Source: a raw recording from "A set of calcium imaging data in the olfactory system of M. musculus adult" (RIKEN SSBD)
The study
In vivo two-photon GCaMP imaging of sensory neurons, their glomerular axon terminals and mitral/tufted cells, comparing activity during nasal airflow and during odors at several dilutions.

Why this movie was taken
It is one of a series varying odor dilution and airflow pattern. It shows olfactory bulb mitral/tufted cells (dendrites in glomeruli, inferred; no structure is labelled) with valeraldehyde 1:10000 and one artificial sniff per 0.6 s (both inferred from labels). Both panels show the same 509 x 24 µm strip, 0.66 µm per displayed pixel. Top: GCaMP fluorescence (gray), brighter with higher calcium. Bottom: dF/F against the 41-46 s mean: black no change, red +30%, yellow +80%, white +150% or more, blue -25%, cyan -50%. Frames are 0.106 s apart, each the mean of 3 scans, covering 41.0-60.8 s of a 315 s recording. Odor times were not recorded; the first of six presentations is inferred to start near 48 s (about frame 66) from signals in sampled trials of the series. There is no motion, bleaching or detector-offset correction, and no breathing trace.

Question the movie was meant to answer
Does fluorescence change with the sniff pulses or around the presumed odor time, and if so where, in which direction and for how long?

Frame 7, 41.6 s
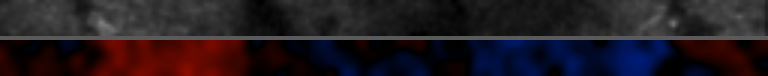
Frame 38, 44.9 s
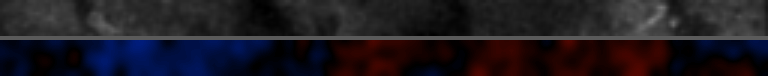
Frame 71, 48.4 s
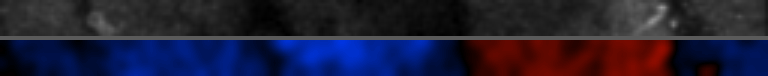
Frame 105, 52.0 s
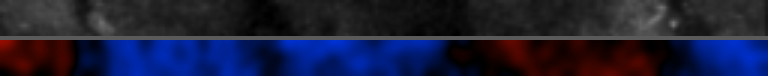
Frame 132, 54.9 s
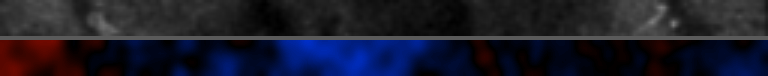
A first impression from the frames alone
Airflow phase, rather than distance, may decide which modules lose their sniff peaks. The odor-excited pair peaks near 49.2 and 49.8 s. Extrapolating the rhythm, the 110 µm territory should peak at almost those same times and the dendrites beyond the gap about 0.1-0.2 s later; both lose their peaks. The 140 µm territory should peak about 0.2 s before each odor peak, and it keeps cycling, although weakly at first. The dendrites beyond the gap lie farther away than this spared territory, so loss does not follow distance. Inference: each odor volley may trigger brief inhibition that cancels airflow input arriving with or just after it. The sustained low level in the 110 µm territory is a caution, since purely phasic inhibition should leave intervals without it, though GCaMP could smooth these. Sparse wiring is the competing explanation, and only three modules are available.

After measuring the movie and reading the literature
Odor weakens airflow rhythm unequally in three regions
In one odor presentation in one mouse recording, strong odor excitation of two neighboring olfactory bulb regions went with loss of about half or more of the airflow rhythm in two other regions and about a fifth in a third with opposite timing, but this single case cannot show that timing is the reason.

The test that would settle the idea, moving the odor to another sniff phase or using the other five presentations, cannot be run on this excerpt, which holds one presentation, three non-excited territories and only one of opposite phase.

Under pulsed airflow every dendritic territory in this strip follows a 0.6 s rhythm. The odor-excited pair peaks 0.14-0.19 s into the cycle, the 110 um territory at 0.09 s and the dendrites beyond the gap at 0.16-0.20 s, but the 140 um territory peaks nearly half a cycle away, at 0.49 s. The first reader's phase grouping is correct.

When odor arrives at about 49.0 s the pair fires two large volleys. The 110 um territory keeps about 40% of its rhythm for two cycles, below all 27 reference cycles. The dendrites beyond the gap fall to 37% and 66%, though they are erratic at rest. The 140 um territory is milder but not spared: its gain is 0.80, and its 49.6 s cycle is smaller than all 27 references. The 110 um and 140 um territories differ securely within this trial; the far dendrites and the 140 um territory do not (6.4% of null windows as extreme). Loss therefore did not visibly follow distance, but that statement is weak. Drift and stray light do not explain the losses.

Does phase decide? The data cannot tell. A constant drop in gain reproduces frames 77-88 to within noise, so the sustained low level in the 110 um territory needs no separate cause. However, a volley-locked signal fits better once the recovery frames are included, so the fits do not choose. Against timed cancellation, one member of the pair fires a third volley at 50.3-50.4 s, just when the suppressed territories' next peaks arrive at full size, unless the other member is the source or that volley is too small.

With continuous airflow the pair still responds, yet the 110 um territory and far dendrites show no clear fall. This suggests, as inference, that airflow-driven activity is what the odor removes, in the bulb or in the nose.

The nearest work opened reports lateral inhibition that is unequal, not distance-graded and related to the recipient's respiratory phase. Others report inhibition across all respiratory phases and suppression of input arriving after an odor volley. The source paper could not be found.

I judge unequal inhibition through the odor window most likely (about 50%), and phase selection possible (13-15%).

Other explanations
1. Phase-selective cancellation, the first reader's idea (about 15%). For: C and E within about 0.1 s of the pair's phase, D about 0.3 s away; deficits in C deepest at 49.2-49.3 and 49.8 s (-0.21, -0.26), relaxing between (-0.07, -0.08), similarly in E; volley-locked fits win when recovery is included. Against: scaling gives the same deficits because it removes most at each module's own peak (inference); full recovery at B's third volley; D is also reduced, and E-D is not secure.
2. Odor acting in the nose, weakening airflow responses of some sensory neurons (about 15%). For: with continuous airflow C and E show no clear suppression. Nothing here separates it from bulbar inhibition; no axon recording. Receptor antagonism in PMC7335155 is a lead only (abstract).
3. Fewer chances for D, whose peaks flank the volleys, plus noise (about 15%). For: cycle ratios 0.83, 0.65, 1.19; D gain 0.64-0.81 by window start.
4. Optical, motion or processing artefact (under 5%). Drift below 0.5 px and clean gaps. Averaging of 3 scans smooths all cycles alike; the 4 um blur is small against the regions; an uncorrected detector offset shrinks dF/F by a fixed factor, which cancels in the within-region ratios. Single-plane strip: out-of-plane tissue is unseen. The main processing limit is excerpting: 19.8 s of 315 s, one of six inferred presentations.

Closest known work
Nearest: PMC6367436 (opened at passages), optogenetic mapping of lateral inhibition onto mitral/tufted cells. Same: inhibition is unequal, roughly constant up to 1 mm, differs between neighbors, and its strength relates to the recipient's preferred respiration phase (strong inhibition mostly in early-phase cells). Differs: phase there marks cell type, not coincidence with a source's volley; spikes; no odor. Left as new here: only one instance of odor weakening airflow rhythm to different degrees in three glomerular-layer territories.
PMC5179112 (passages): glomerular light stimulation across respiratory phases; excitation was gated by phase, inhibition was not, which counts against phase selection. Single cells, light.
PMC12236928 (passages): odor suppresses mitral/tufted responses to glomerular input arriving after about 30 ms, for over 180 ms. Timing matters there too, but for input within a sniff, not airflow rhythm.
PMC4801895 (passages): surround inhibition brief (under 50 ms), uneven, distance-dependent; this counts against inhibition lasting the whole odor window from a single volley. Optogenetic, no odor.
PMC3566643 was tried but was not in the open collection.

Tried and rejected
Motion and stray light as the cause: drift below 0.5 px, no comparable odor signal in dark gaps. Total loss of rhythm in C: about 40% remains in phase. Phase gradients inside a territory as a test: phase nearly uniform within C and D. The continuous movie as a phase control: no sniff rhythm. D untouched: its 49.6 s cycle is below all 27 reference cycles. The low level in C as proof of extra tonic inhibition: scaling over frames 77-88 reproduces it. My own claim that the fits favor constant gain over a volley-locked signal: withdrawn, since it reverses when recovery frames are included. Colour-decoding error as the cause: corrected decoding changes little. Top-panel dF/F was not used for sizes because it overstates the colour-panel scale about twofold (slopes 0.33-0.57).

